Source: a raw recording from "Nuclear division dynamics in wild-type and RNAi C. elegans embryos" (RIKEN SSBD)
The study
A collection of 3D time-lapse DIC recordings of early C. elegans embryos, either wild type or with one gene silenced by RNAi, made to measure nuclear division dynamics.

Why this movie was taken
It is one recording of many, not chosen for what it shows, so it may be uneventful. It shows one embryo after RNAi of mdh-1 (F20H11.3). The record also holds a second mdh-1 RNAi movie and four wild-type (N2) movies. Imaging is label-free DIC, so there is no fluorescent marker and contrast comes from optical differences in the specimen. The six panels (three across, two down) are six focal planes of the same embryo, 3.5 µm apart, in reading order; a nucleus can pass from one panel to the next, and material between planes may be missed. Scale 0.158 µm per pixel. 180 frames, 40 s apart, 0 to 119.3 min. Time zero is the start of recording; time since fertilisation is not recorded, and anterior is not marked. Each frame was shrunk and divided by its median brightness, so overall brightness changes between frames are not meaningful. 19 frames are missing and appear black. RNAi method and timing are not given.

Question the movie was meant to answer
When and where do nuclei divide in an early embryo with mdh-1 silenced, and do these divisions differ from those in wild type?

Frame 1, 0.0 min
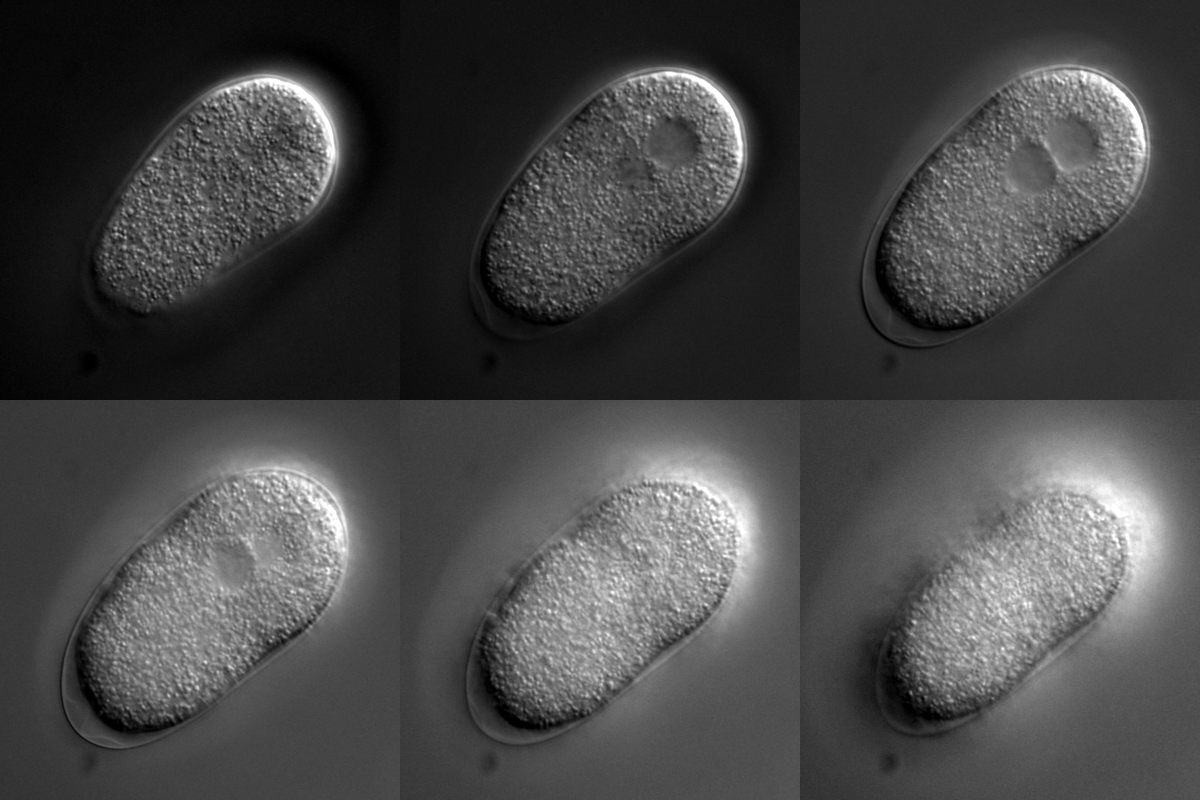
This is a one-cell C. elegans embryo, just before its first mitosis. In other work, the oocyte pronucleus migrates to meet the sperm pronucleus in the posterior half. The pair and its centrosomes then move to the centre and rotate, and a spindle pulled posteriorly divides the zygote into a larger AB and a smaller P1. Maternal proteins and stored yolk drive these early cycles.

The RNAi target, mdh-1 (F20H11.3), encodes a malate dehydrogenase, probably the mitochondrial enzyme that makes oxaloacetate and NADH in the TCA cycle. The movie asks whether losing it alters when and where nuclei divide, perhaps through the ATP supply. How far the enzyme was depleted is unknown.

The two pronuclei already lie side by side, round and smooth because they exclude the yolk granules and organelles that roughen the cytoplasm. They span several middle planes, so they are tilted in depth. Both still have clear boundaries, so their envelopes have probably not broken down. Their meeting place near one end suggests that end is posterior. A shallow dent in one flank is probably a relaxing pseudocleavage furrow. So far, oogenesis, fertilisation and pronuclear meeting have all succeeded, and nothing here is clearly abnormal.

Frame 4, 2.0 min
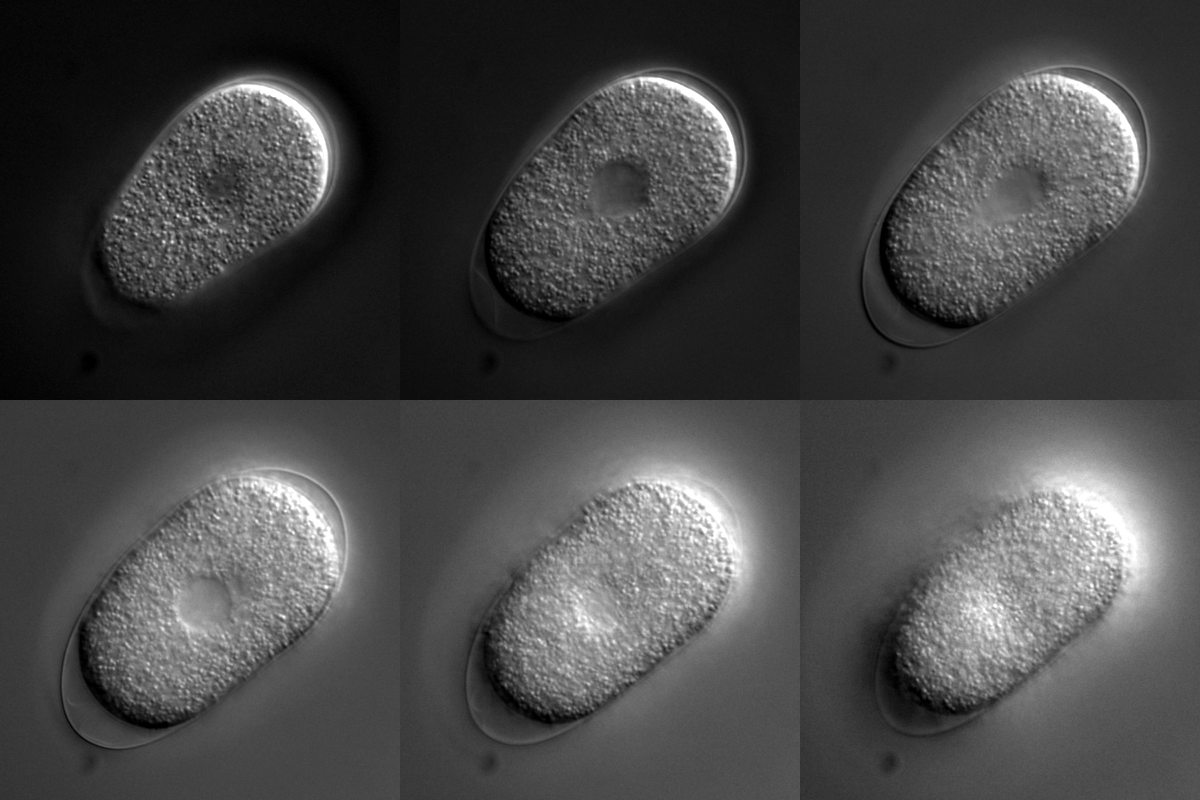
The pronuclear pair is being carried away from the presumed posterior end to the centre of the zygote, and it is turning as it goes. The pronucleus in the upper planes moves about a fifth of the egg's length in 2 min, mostly in the first 80 s, and then slows. In other work, dynein pulling on the asters' microtubules drives this centration. The pronuclei also change from mainly side by side to nearly stacked in depth, one in the upper planes and the other deeper. Because the centrosomes usually sit across the line joining the pronuclei, this turn could bring their axis into the focal plane, though I cannot resolve them. Faint streaks in the granules nearby are probably growing asters.

The furrow has relaxed and the flank is smoother, as expected for pseudocleavage. The cell has meanwhile drawn back from the eggshell at the presumed posterior end, probably as its cortex rounds up. The pronuclear outlines persist, so mitosis is not yet evident. Centration works despite the RNAi.

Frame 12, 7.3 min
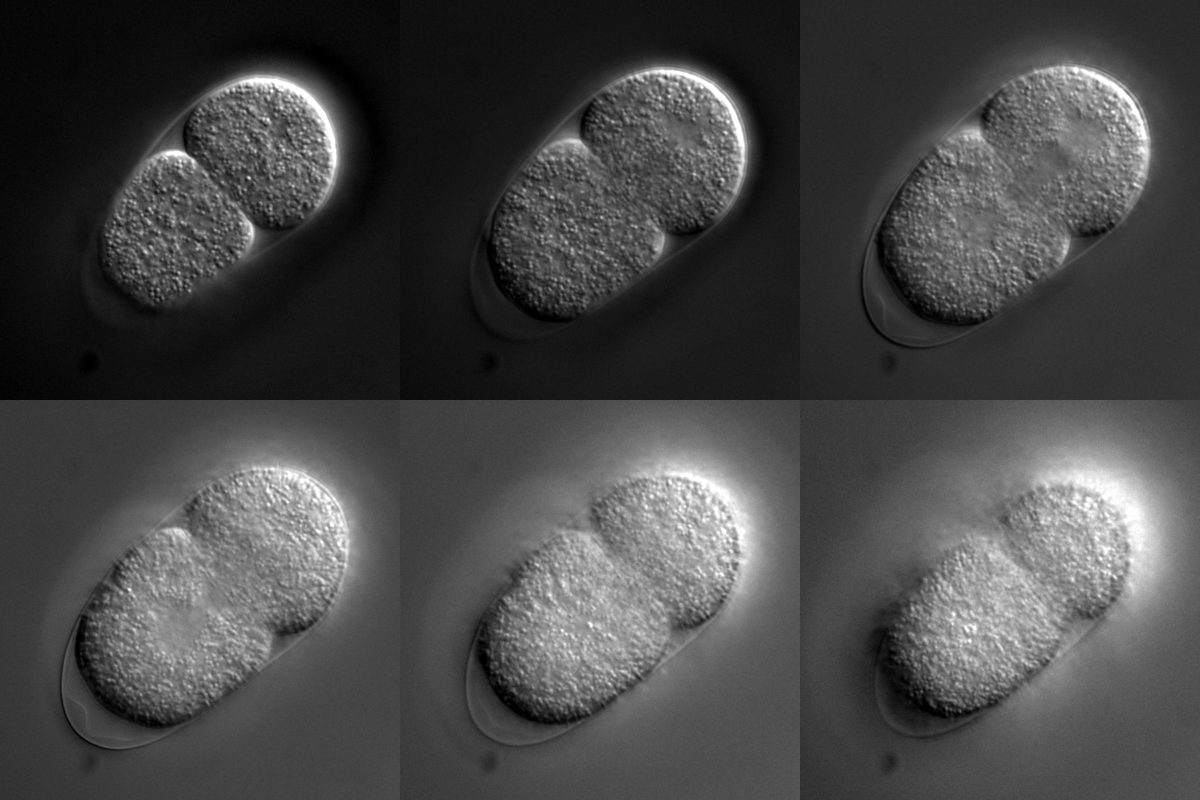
The zygote has gone through its first mitosis and is now dividing unequally. By 2.7 min the pronuclear outlines are losing their roundness, and by 4.0 min the clear discs have shrunk to small, ill-defined patches as granular cytoplasm closes in, so the envelopes have probably broken down. Streaks in the granules at 4.0-4.7 min fit spindle asters. At 6.0 min two granule-poor areas lie well apart along the long axis, one in each half, which fits an anaphase spindle, and the posterior cortex has spread back against the shell. No deep furrow has formed yet.

By 7.3 min a furrow, probably an actomyosin ring, cuts in from both flanks. A boundary spans the cell in the uppermost plane, but none is clear across the middle planes, so cytokinesis may be unfinished. The cell at the presumed posterior end is smaller, making it P1, which confirms the polarity. Smooth, granule-poor zones lie in P1 in the upper planes and in AB deeper down, suggesting a spindle tilted in depth; they are probably centrosomal areas and reforming nuclei. So far, mdh-1 RNAi leaves spindle assembly, asymmetry and furrowing intact.

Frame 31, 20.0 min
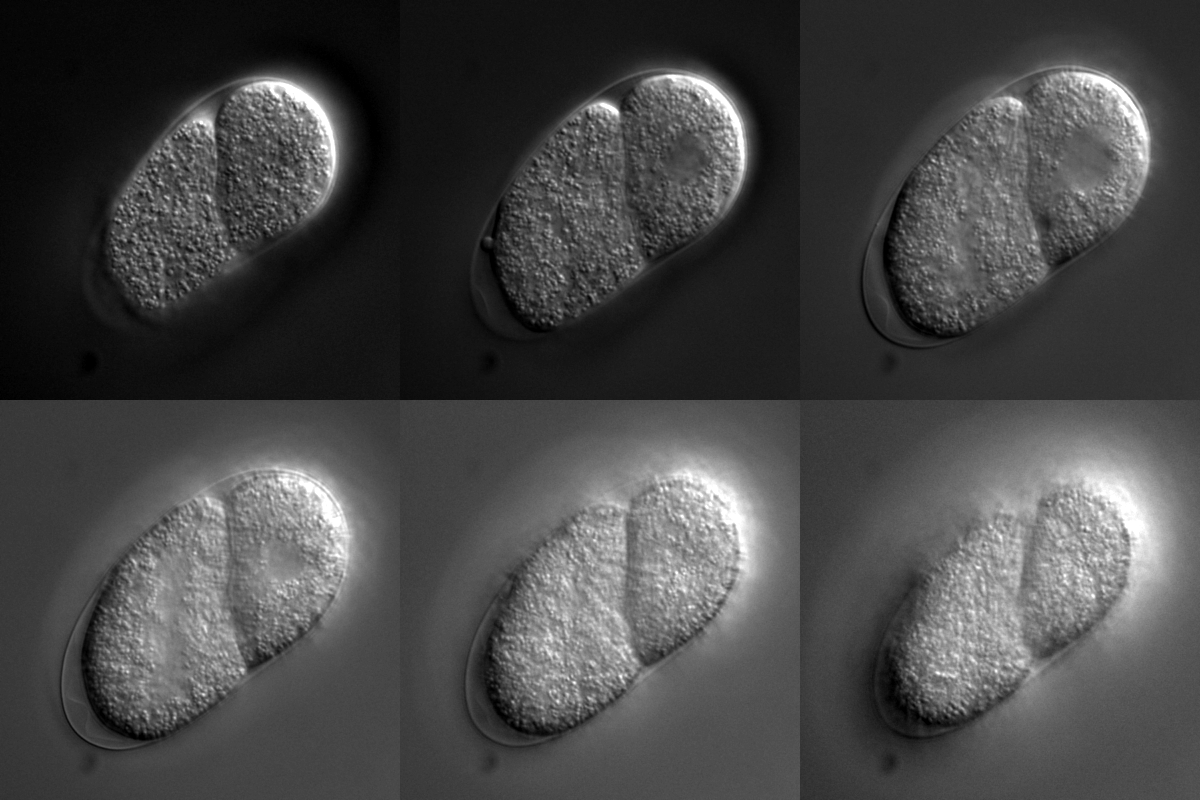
AB and P1 have completed cytokinesis and passed through interphase, and AB is dividing first. By 9.3 min a boundary separates them through all planes. Their nuclei, small at first, round up by 11.3 min and swell, excluding granules, probably by nuclear import. AB's nuclear outline is lost between 13.3 and 18.0 min while P1's stays round, so the normal asynchrony, which in other work comes from unequal sharing of cell-cycle regulators, survives the RNAi.

At 18.0 min AB is rounded, bulging into P1. By 20.0 min it has stretched obliquely, with a clear band along its length, which suggests anaphase on a spindle aligned that way; no furrow is visible yet. The AB-P1 boundary has swung round sharply within those 2 min, probably because the confining eggshell skews AB as it elongates, letting one end slide along P1. P1's nucleus is now losing its crisp outline, so it is probably entering mitosis. A small body at AB's outer edge is probably a polar body, consistent with AB being anterior.

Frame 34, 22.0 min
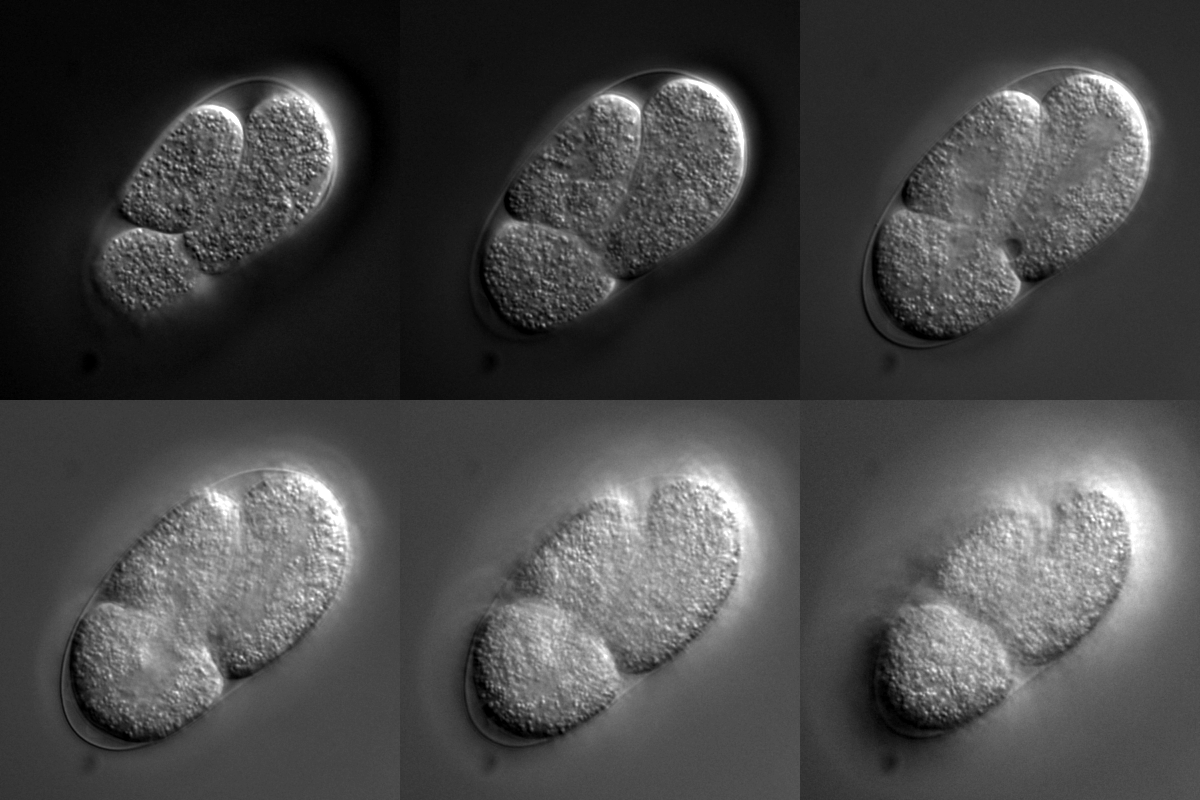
AB is splitting into ABa, at the anterior end, and ABp, lying along the flank beside P1. This confirms that the clear band at 20.0 min was AB's anaphase spindle. By 21.3 min the furrow has cut deeply from AB's free outer side, and by 22.0 min a boundary crosses AB in the upper planes. It remains incomplete in the middle planes, where granule-poor cytoplasm still links the daughters near P1. The ingression is therefore lopsided, probably because the contractile ring closes more easily from the free surface than from the P1 contact.

P1 has followed within about 2 min: its round nuclear area gives way to a clear streak along the cell's length, and P1 stretches beside ABp toward ABa. This is probably its spindle, perhaps entering anaphase, although no furrow is visible. In other work, P1's spindle lies along the anterior-posterior axis and AB's across it, and the shell skews AB. The short AB-P1 delay and these spindle directions look normal despite mdh-1 RNAi.

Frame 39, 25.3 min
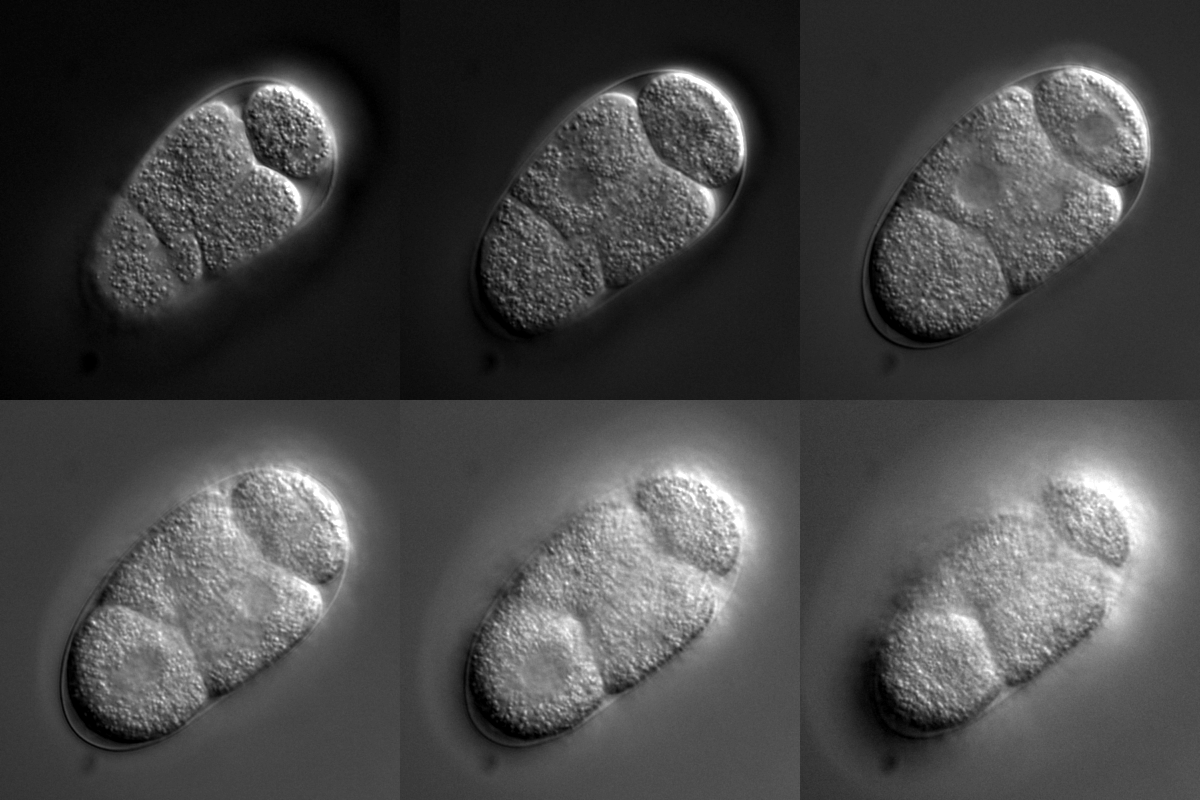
The embryo reaches the four-cell stage as P1 divides unequally into a larger EMS and a smaller P2 at the posterior end, confirming that P1's streak was its spindle, already in or close to anaphase. A furrow is deep by 22.7 min, and by 23.3 min P2 is set apart through all planes. In other work, P1's spindle sits off-centre toward the posterior, making the germline daughter smaller; the size difference here fits that. The ABa-ABp boundary is now complete too, so the lopsided AB furrow closed.

The daughters are rebuilding nuclei, AB's first: ABa's and ABp's are distinct by 23.3 min, EMS's and P2's by about 24.7 min. ABa's nucleus drifts from beside the new boundary toward the cell centre, probably as microtubules recentre it. P2 meets both ABp and EMS, the contact that in other work carries Notch and Wnt signals. The ABp-EMS boundary is hard to trace, probably because it is oblique. Division order and asymmetry still look normal after mdh-1 RNAi.

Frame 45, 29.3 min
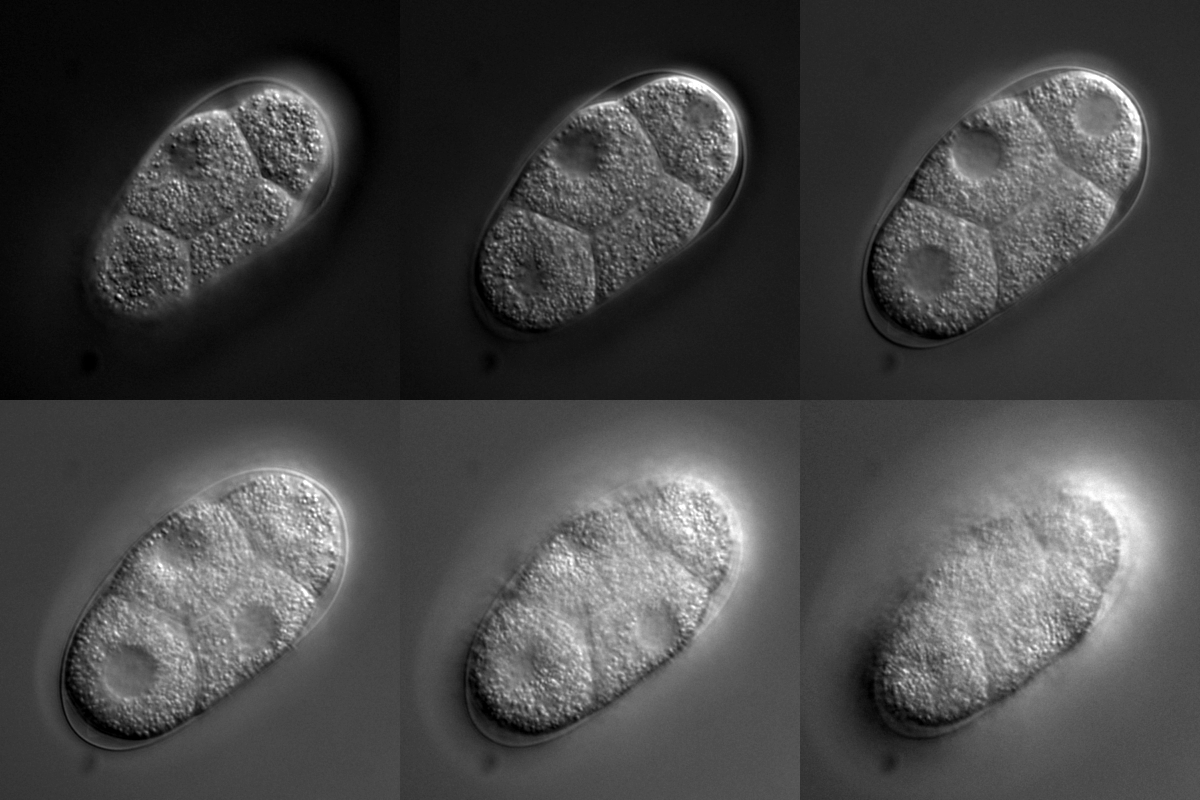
The four cells are in interphase and packing together while their nuclei grow; none has visibly re-entered mitosis. By 27.3-28.0 min a straight ABp-EMS boundary can be traced in the upper planes, and a blunt ABa lobe that indented its neighbours at 25.3-26.0 min has given way to an angular three-cell junction. The gaps beside P2 shrink as P2 spreads against ABp and EMS. Relaxing cortical tension after cytokinesis, together with adhesion within the shell, probably drives this flattening. ABa and P2 remain apart, the usual diamond arrangement.

Nuclear import probably swells the nuclei, which are larger in ABa and ABp than in EMS and P2, consistent with the AB lineage staying ahead. ABp's nucleus moves toward its free flank and into upper planes, ABa's also rises, and EMS's sinks, so the cells may be rolling or sliding slightly. All four nuclear outlines persist. The arrangement and the AB lead look normal after mdh-1 RNAi.

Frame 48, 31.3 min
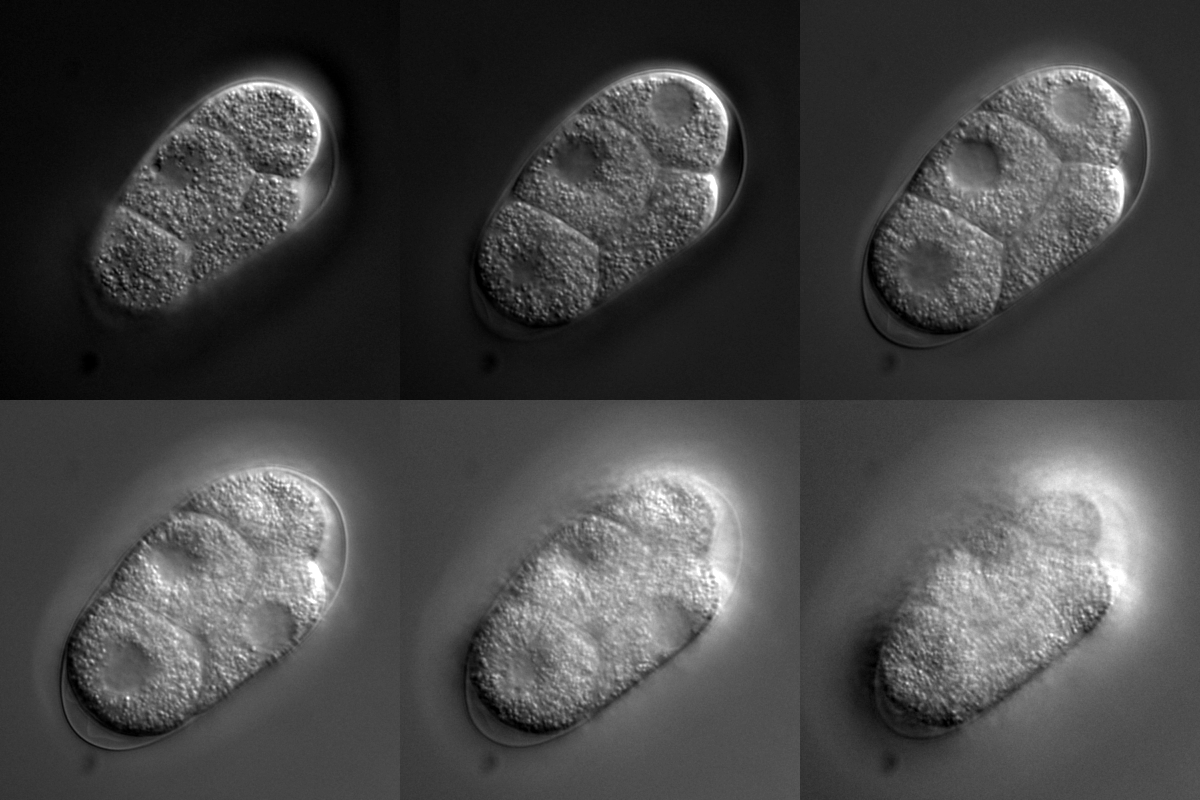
The four cells are shifting against one another before the next division, with P2 and EMS moving most. By 30.0 min a cleft opens where they meet at the posterior end. P2 then slides anteriorly along ABp's free flank while EMS bulges into the posterior space, and most of this is done by 30.7 min. P2's outer surface rounds and withdraws from the shell. The ABp-P2 boundary now curves into P2, which suggests that ABp is stiffening and pushing on it. Rising cortical actomyosin tension ahead of mitosis, with weaker adhesion at the P2-EMS junction, could explain this, as could passive slipping in the shell.

The nuclei follow their cells: P2's moves with it and sharpens in an upper plane, and EMS's lies nearer its posterior surface. All four persist, so no mitosis is confirmed. ABa's nucleus looks less smooth at 31.3 min, possibly prophase or a slight change of depth. P2 still contacts ABp and EMS. Whether this shift is a normal variation or an mdh-1 effect needs the wild-type movies.

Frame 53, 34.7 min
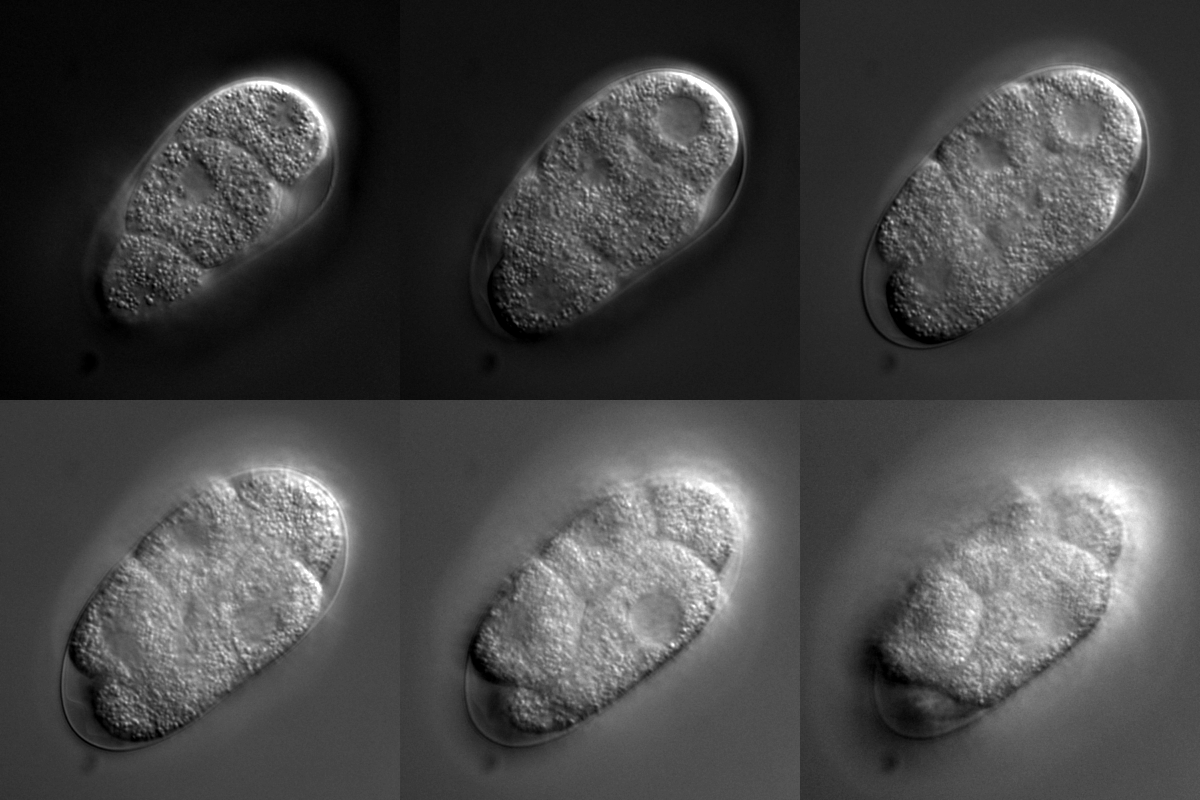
ABa and ABp have re-entered mitosis ahead of EMS and P2, so the AB lead continues. Their nuclear discs blur and shrink from about 32.0 min, probably as the envelopes break down. By 33.3 min ABa has clear areas in both shallow and deep planes, suggesting a spindle tilted steeply in depth. Between 34.0 and 34.7 min a notch cuts rapidly into ABa's anterior surface. Its forming daughters lie obliquely, one shallow on the EMS side, the other deep on ABp's side. ABp also has clear areas in upper and middle planes, probably separating spindle poles or reforming nuclei, but I cannot trace its furrow.

In other work, these cells divide left-right and then skew through chiral cortical flow. The tilt fits this, though handedness cannot be read here.

EMS and P2 keep round nuclei. As ABp spreads across the shallowest plane, EMS shifts deeper and P2 returns to the posterior end, so the earlier P2 slide was reversible. AB-lineage furrows are about 13 min apart, with no obvious delay after mdh-1 RNAi.

